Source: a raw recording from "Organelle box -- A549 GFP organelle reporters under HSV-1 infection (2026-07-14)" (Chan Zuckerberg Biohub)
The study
Live A549 human lung adenocarcinoma cells, each well carrying one of six GFP-tagged organelle markers, are left uninfected or given mCherry-tagged herpes simplex virus 1 (HSV-1) at MOI 3 and imaged by spinning-disk confocal every 3 h.

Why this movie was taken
It is one field of well D3 (virus added), one of 32 infected and 18 uninfected fields with this marker, collected so that cells with and without virus can be compared. It was not chosen for what it shows and may be uneventful. Top left: GFP, labelled ATG101 (autophagosome formation sites); the name is doubtful, as the pattern matches EDC4 (P-bodies) on other plates and two lines may have been swapped. Top right: label-free phase, one plane. Bottom left: viral mCherry, reporting infected cells, one plane. Bottom right: Hoechst (DNA), one plane. Six frames at 0, 3, 6, 9, 12 and 15 h after virus addition; 0.351 µm per pixel. GFP is a maximum projection that may not span the cells' whole depth. Fluorescence is reduced in size, with fixed contrast and gamma 0.7; bright parts can saturate. Bleaching, drift and focus are uncorrected. Cells can move, divide or detach unseen between frames.

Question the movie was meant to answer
Do the GFP pattern, cell shape, viral mCherry and DNA stain change over 15 h after virus addition, and if so in which cells and when?

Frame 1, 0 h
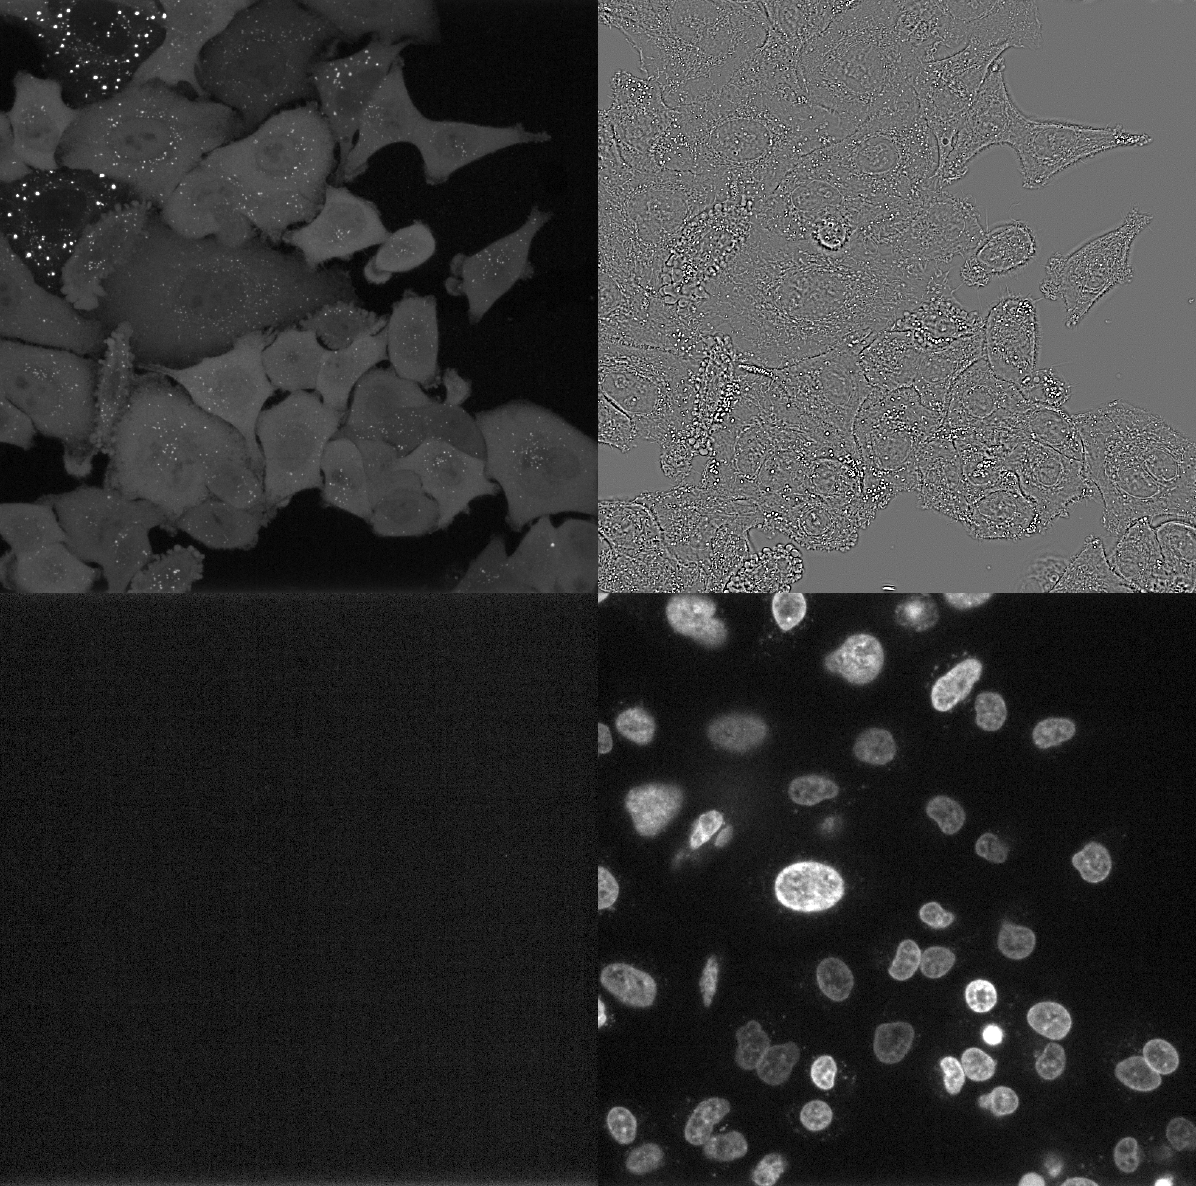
These A549 lung carcinoma cells form a crowded, mostly spread epithelial sheet with open ground beside it, and no viral gene expression is detectable yet: mCherry is at background everywhere, as expected at the start. HSV-1 must first fuse with the cell, ride microtubules to the nucleus and inject its DNA through a nuclear pore. Its genes are then expressed in a cascade, and replication compartments grow in the nucleus, typically pushing host chromatin aside. The experiment asks whether the GFP-tagged compartment, cell shape and DNA change along with this.

In most cells the GFP protein is split between a diffuse pool and small cytoplasmic puncta. Two neighbouring large cells instead hold it in big, bright granules with little diffuse signal, so they differed before infection could have acted, perhaps through expression level or stress. Puncta could be autophagosome formation sites if the label is ATG101, or P-bodies, condensates of mRNA-decay proteins, if it is EDC4; this frame cannot decide.

Most nuclei are smooth ovals with textured chromatin and dark, probably nucleolar, gaps. Their size and Hoechst brightness vary widely, probably reflecting differing DNA content and dye uptake. One small, uniformly intense nucleus is probably dying, and a few cells have knobbly, retracted edges, so some stress predates the virus.

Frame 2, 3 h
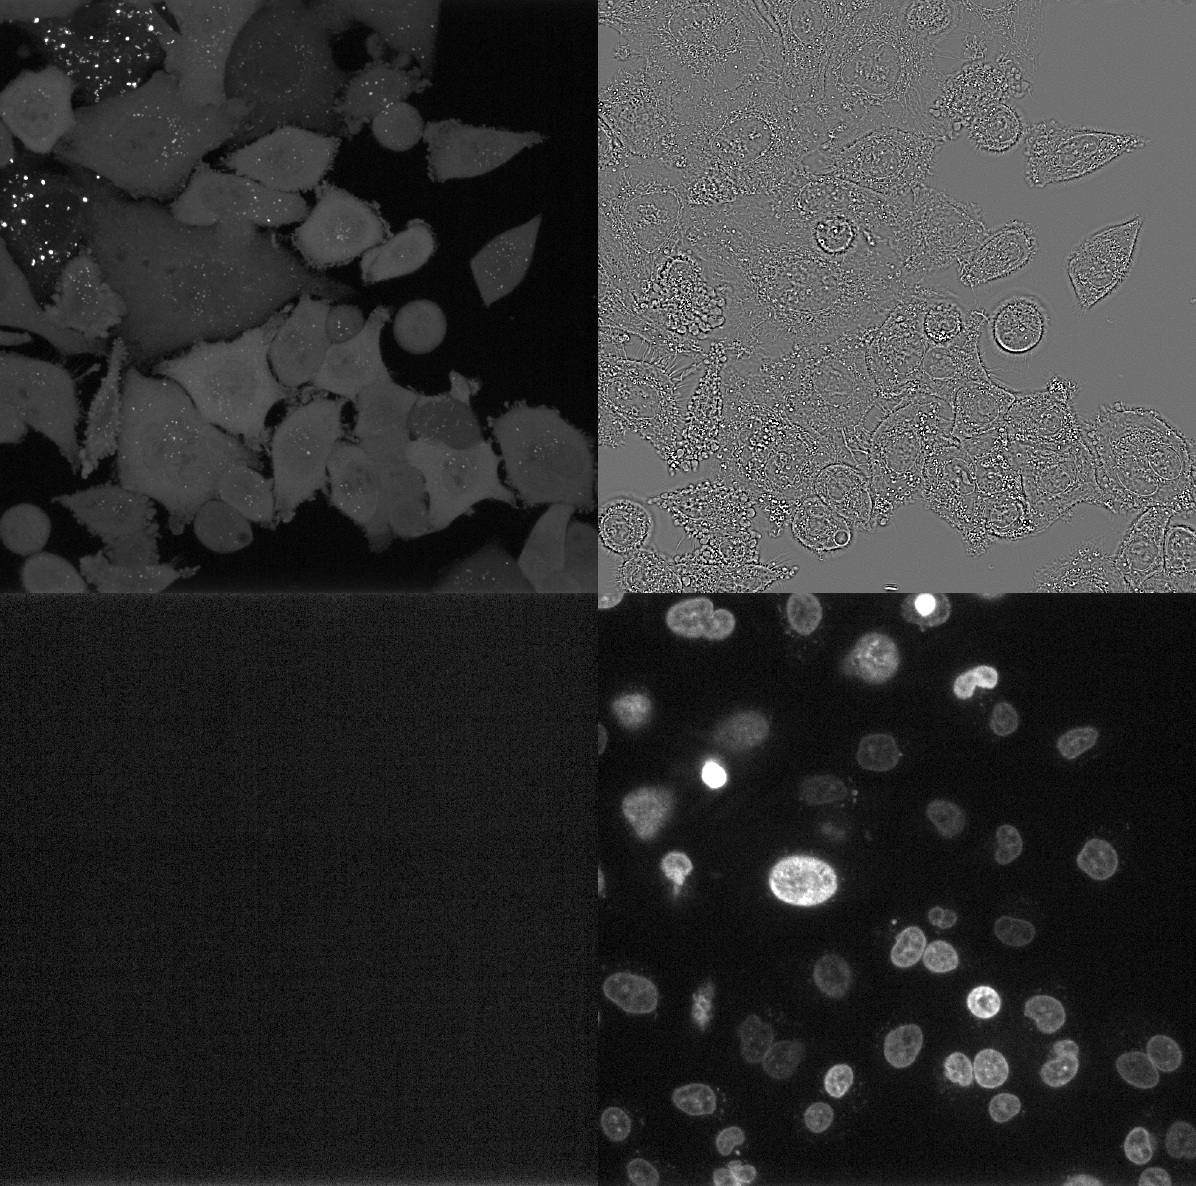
Several cells are losing their spread shape before any viral mCherry is detectable. A cell at the sheet's open edge has become a smooth sphere, others inside and below the sheet have rounded too, and many neighbours now have knobbly, retracted rims. The edge sphere's nucleus is still a smooth, dim oval without condensed chromosomes, so it is not rounding for mitosis; it has probably weakened its adhesions and rebuilt its cortical actin. HSV-1 causes such rounding, and a reporter can lag behind entry and early gene expression. In three uninfected fields the cells instead cover about 7 to 12% more ground at 3 h, so stress from imaging alone is the weaker explanation, though a handling difference between wells remains possible.

Puncta look fewer or fainter in many cells, while the two granule-rich cells keep theirs. Uninfected cells lose puncta over the same 3 h, at least as strongly, so this early thinning cannot be credited to the virus.

Two compact, saturated nuclei are newly visible, probably dying cells, and one nucleus in a shrunken, blebbed cell has become bent and two-lobed. The earlier condensed nucleus is gone, perhaps detached. Most other nuclei keep interphase texture, with no clear replication compartments.

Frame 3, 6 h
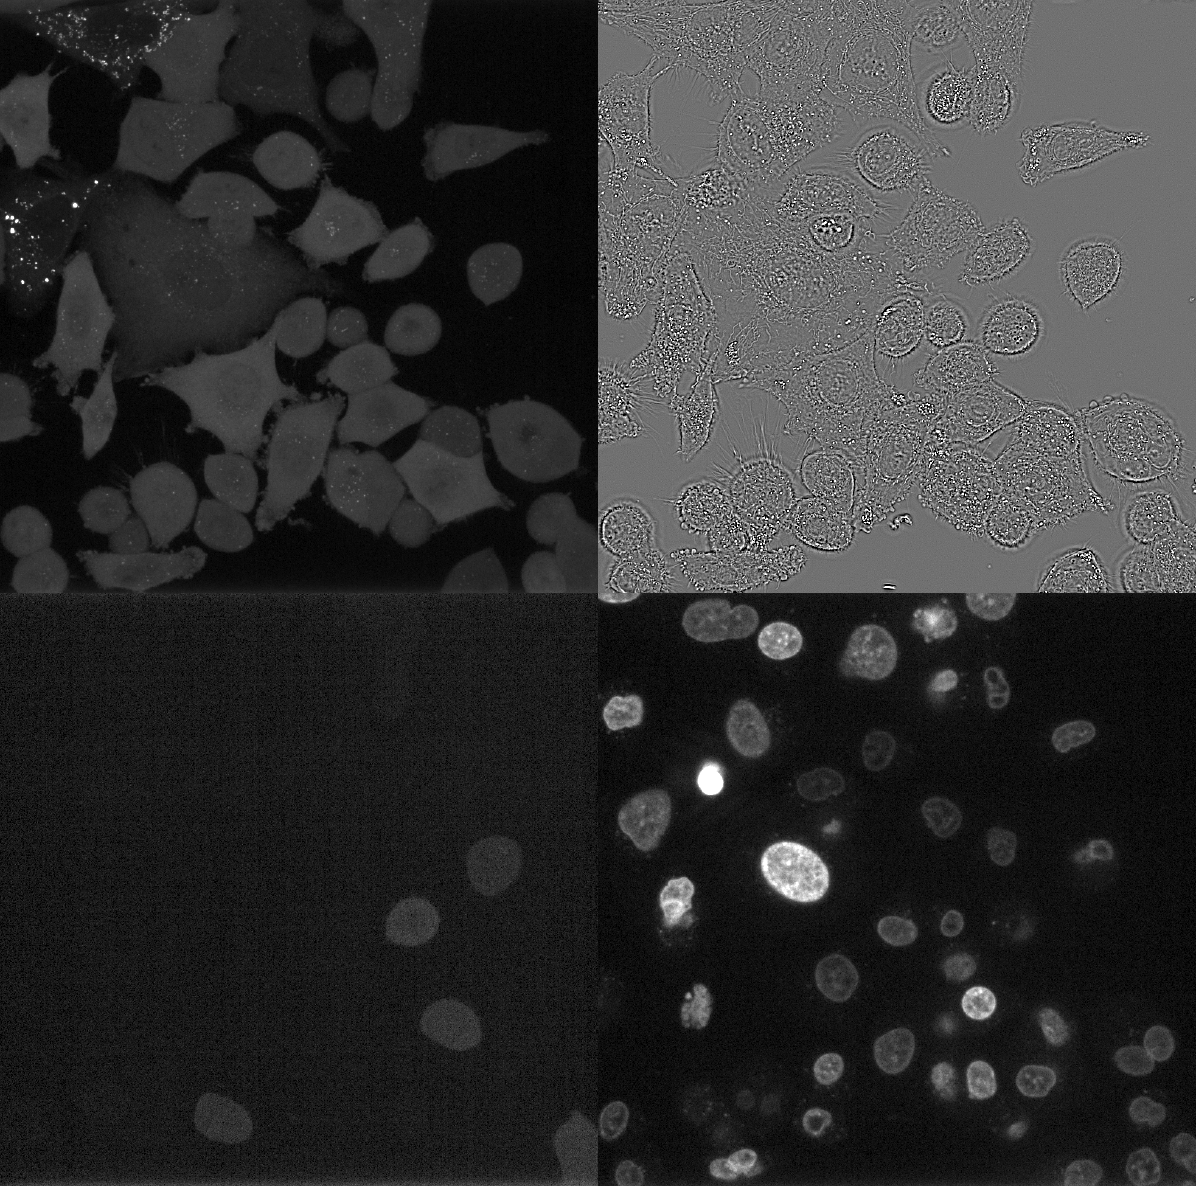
Viral gene expression is now detectable in at least six cells: mCherry fills five bodies faintly and is barely above background in a sixth, a spread cell at the sheet's margin, while most neighbours stay dark. Infection is progressing unevenly despite the shared inoculum. The open-edge sphere and one positive cell below the sheet were already round at 3 h, and another had already drawn in, which strengthens the case that the virus drove their early rounding, ahead of a detectable reporter. The angular cell beyond the edge also rounded as it turned positive. Many more cells have rounded without mCherry, some leaving thin retraction fibres; they may be at an earlier stage, or stressed.

Nuclei are changing too. That edge cell's smooth oval is now a small, distorted ring, and a positive cell below the sheet has chromatin around a dark centre. A nucleus drawn into two rings overlies the barely positive spread cell, so it need not be a change without infection. This fits replication compartments pushing chromatin outward, though collapse is possible. The edge sphere's nucleus is nearly lost, perhaps from focus.

GFP in positive cells is mostly diffuse with few puncta, whereas the mCherry-negative granule-rich cells keep theirs. Because puncta are also sparse in many negative cells, the link to infection remains uncertain.

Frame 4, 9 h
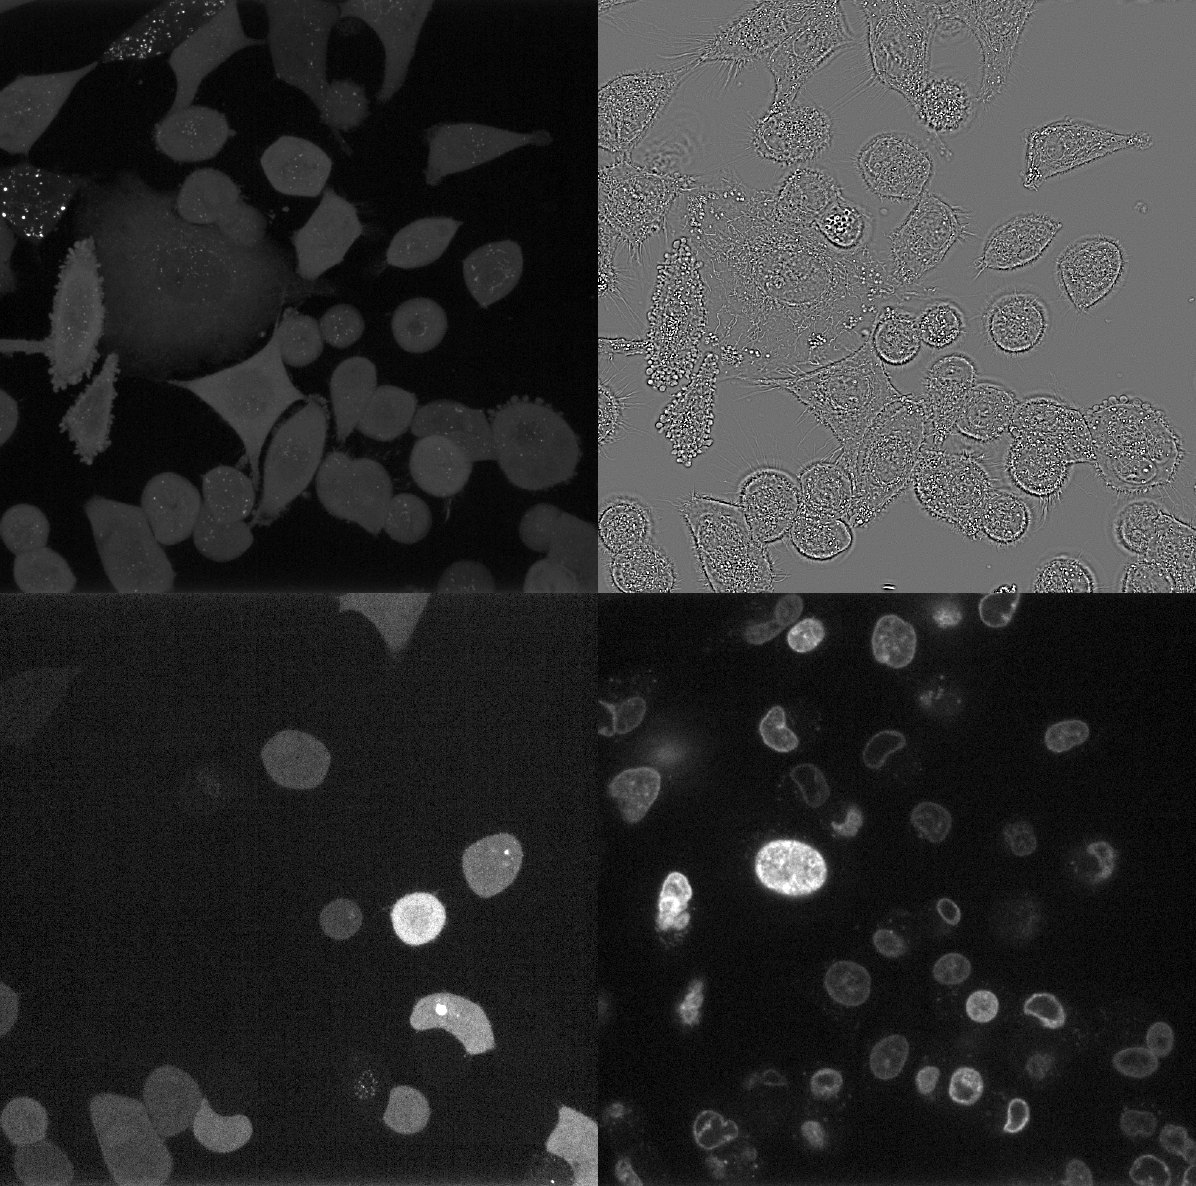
Infection has moved from first detection to strong viral gene expression. About eighteen cells now clearly carry mCherry, with two more near the detection limit, against six at 6 h. The open-edge sphere has brightened most, so cells are still progressing at different rates. The edge teardrop cell and a crescent-shaped cell have each gained an mCherry focus overlying the nucleus, while two otherwise near-dark cells show fine nuclear-region dots. These may be sites where tagged viral protein gathers for replication or capsid assembly, but the tag is unspecified.

Several positive nuclei have become hollow, with Hoechst confined to a rim. The crescent cell's nucleus was a textured oval at 6 h, which strengthens the case for replication compartments displacing chromatin. One hollow nucleus belongs to a still-spread positive cell, so rounding need not come first.

The sheet is separating as cells retract, whereas sheets in uninfected wells go on spreading over the same hours, so the retraction is linked to infection. Two heavily blebbed cells stay mCherry-negative; both already had knobbly surfaces at 0 h, so their blebbing began before the virus could have acted and stress is the likelier cause. GFP remains mostly diffuse in positive cells; the granule-rich cells, still negative, keep their puncta.

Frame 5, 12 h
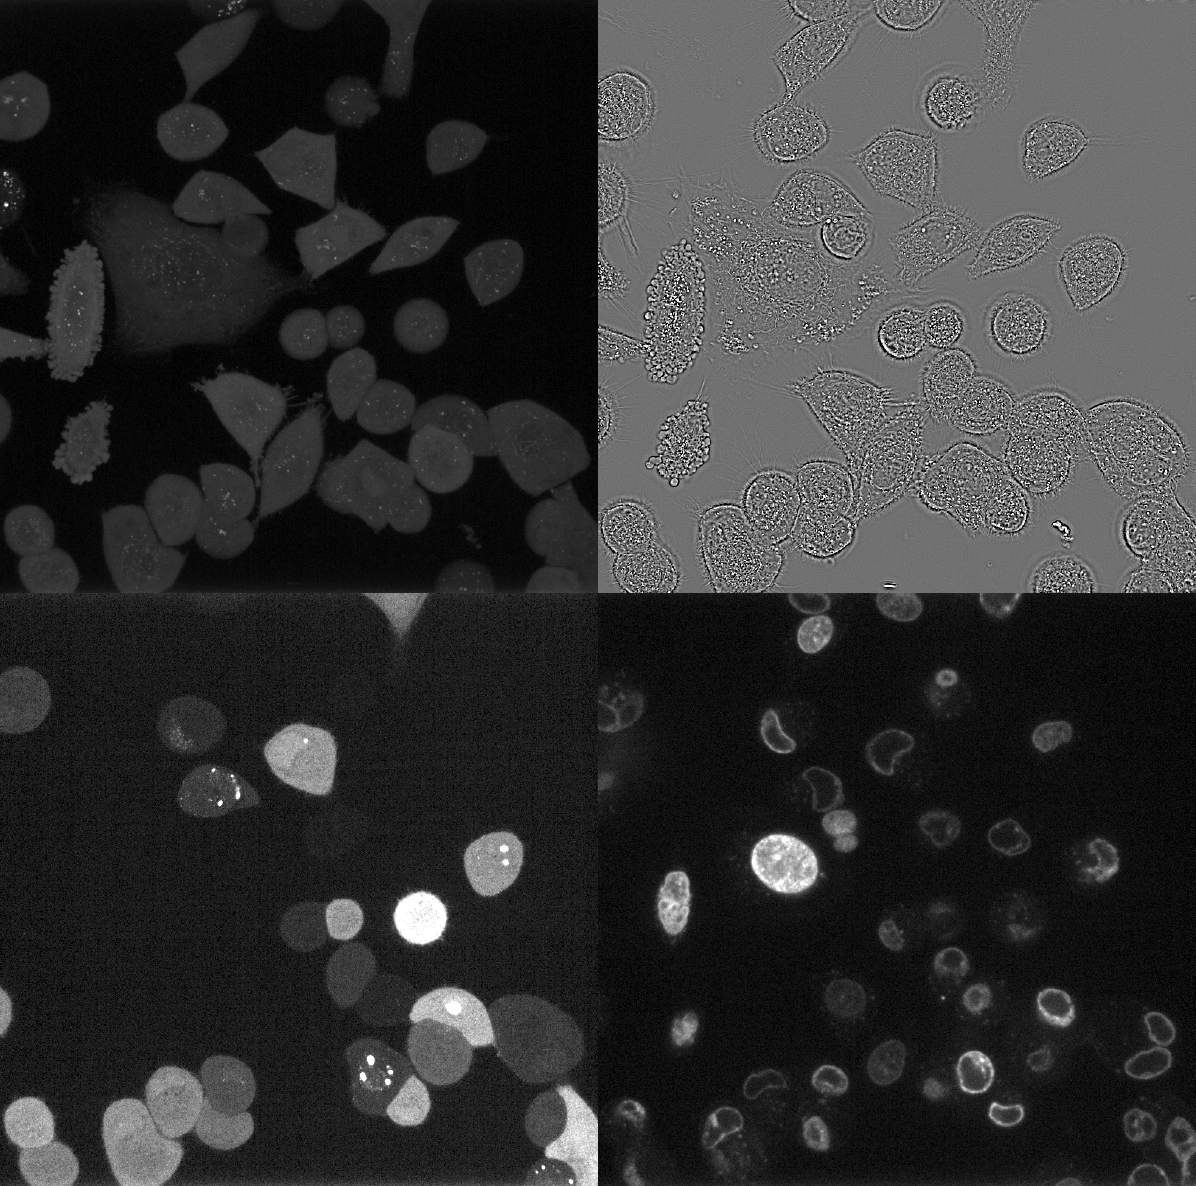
Infection now reaches most of the field: close to thirty cells carry mCherry, up from about eighteen, while positive cells such as the open-edge sphere, now saturated, keep brightening. The many faint newcomers are probably slower first-round infections, though early spread from neighbours is possible.

The two cells with fine nuclear-region dots at 9 h now hold a few large foci, and another newly positive cell shows the fine dots. This fits replication compartments that start small, then grow and merge, as tagged ICP4 shows in other cell types (PMC6832731), although the tag here is unspecified. One of these nuclei changed from textured to rim-bright meanwhile. Hollow nuclei are more common, including one in a spindle cell still without mCherry, so chromatin can change before the reporter is detectable. No nucleus of this kind was seen in the uninfected fields examined.

Shape does not track infection simply: the large knobbly cell smoothed as it turned faintly positive, and a positive cell became angular again. Both blebbed cells stay negative. GFP puncta look slightly clearer in several cells, but uninfected wells show a similar small rise at this time point, so focus or imaging is the likely reason; the granule-rich cells have largely left view.

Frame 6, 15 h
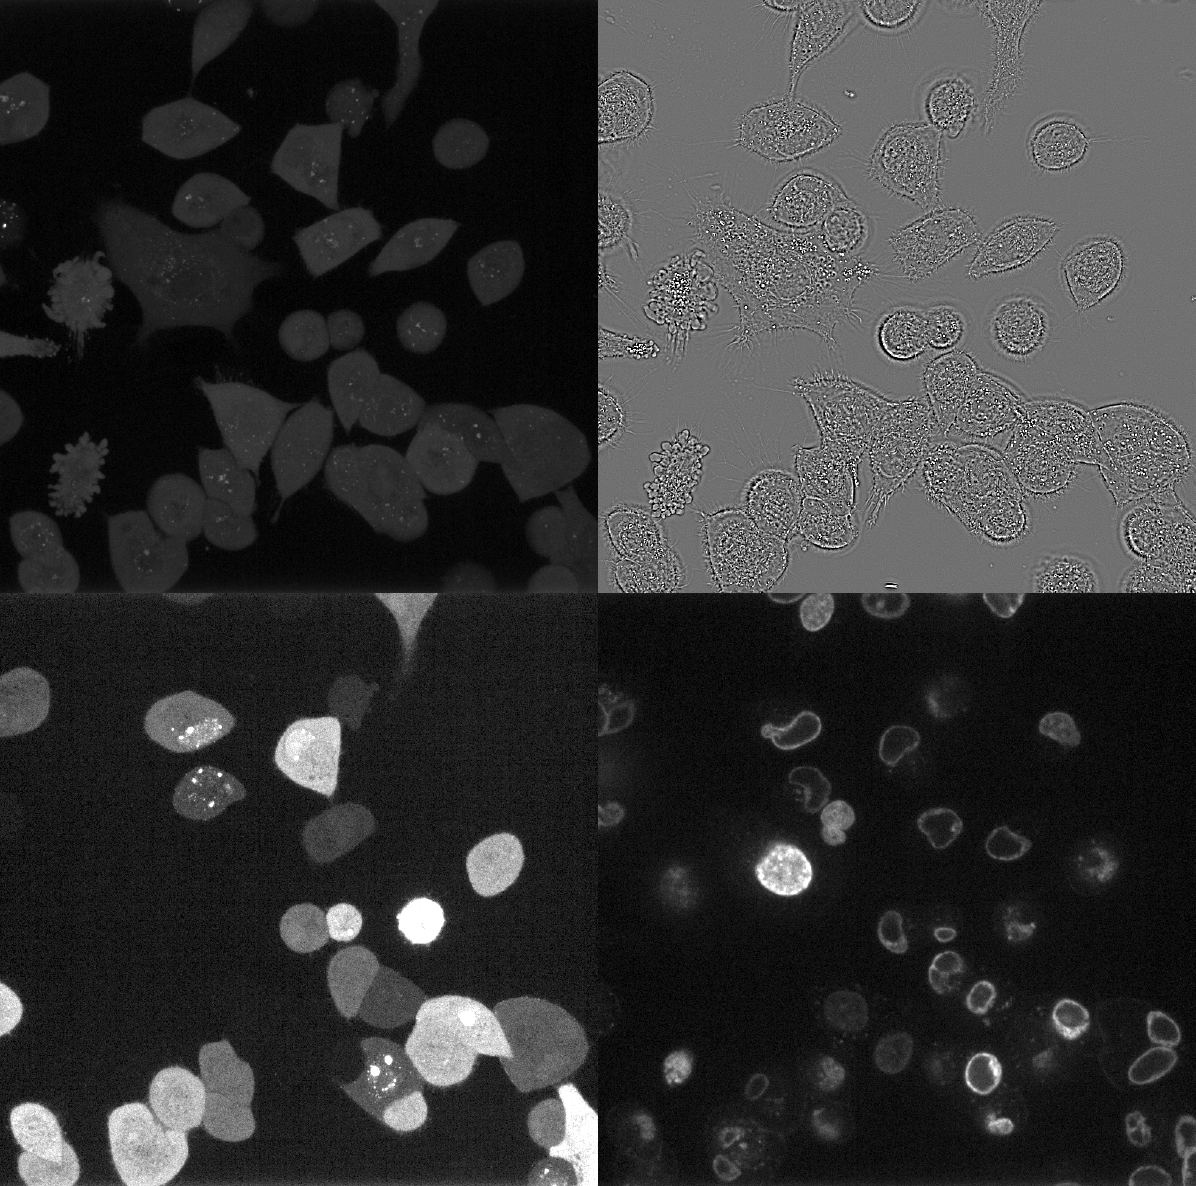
Infected cells are now mainly intensifying viral gene expression rather than being joined by many newcomers. Most positive cells brightened, including the round cell against the crescent cell, which nearly matches it. The few newcomers are faint; one is the granule-rich cell at the field's margin, mCherry-negative until now, so its unusual GFP pattern does not make it resistant. Touching cells elsewhere keep sharply different mCherry levels, arguing against widespread fusion.

The cell with fine nuclear-region dots at 12 h now also holds large foci, and its crescent nucleus has become a hollow ring with a small bulge. This supports growing replication compartments pressing chromatin outward. The teardrop cell has lost its two foci, through dispersal or focus. A quadrilateral cell whose reporter was barely detectable at 12 h is now clearly positive, as its chromatin retreats to the rim; the spindle cell remains hollow but negative.

Both blebbed cells have sprouted longer protrusions without mCherry, probably dying. The large spread negative cell is retracting, its nucleus smaller and more clumped. GFP puncta persist in several positive cells, including the bright sphere, so strong infection does not abolish them. Uninfected fields have by now lost about 60 to 80% of their puncta per cell, against about half here, so infection is not what thins them and infected cells may even retain more.

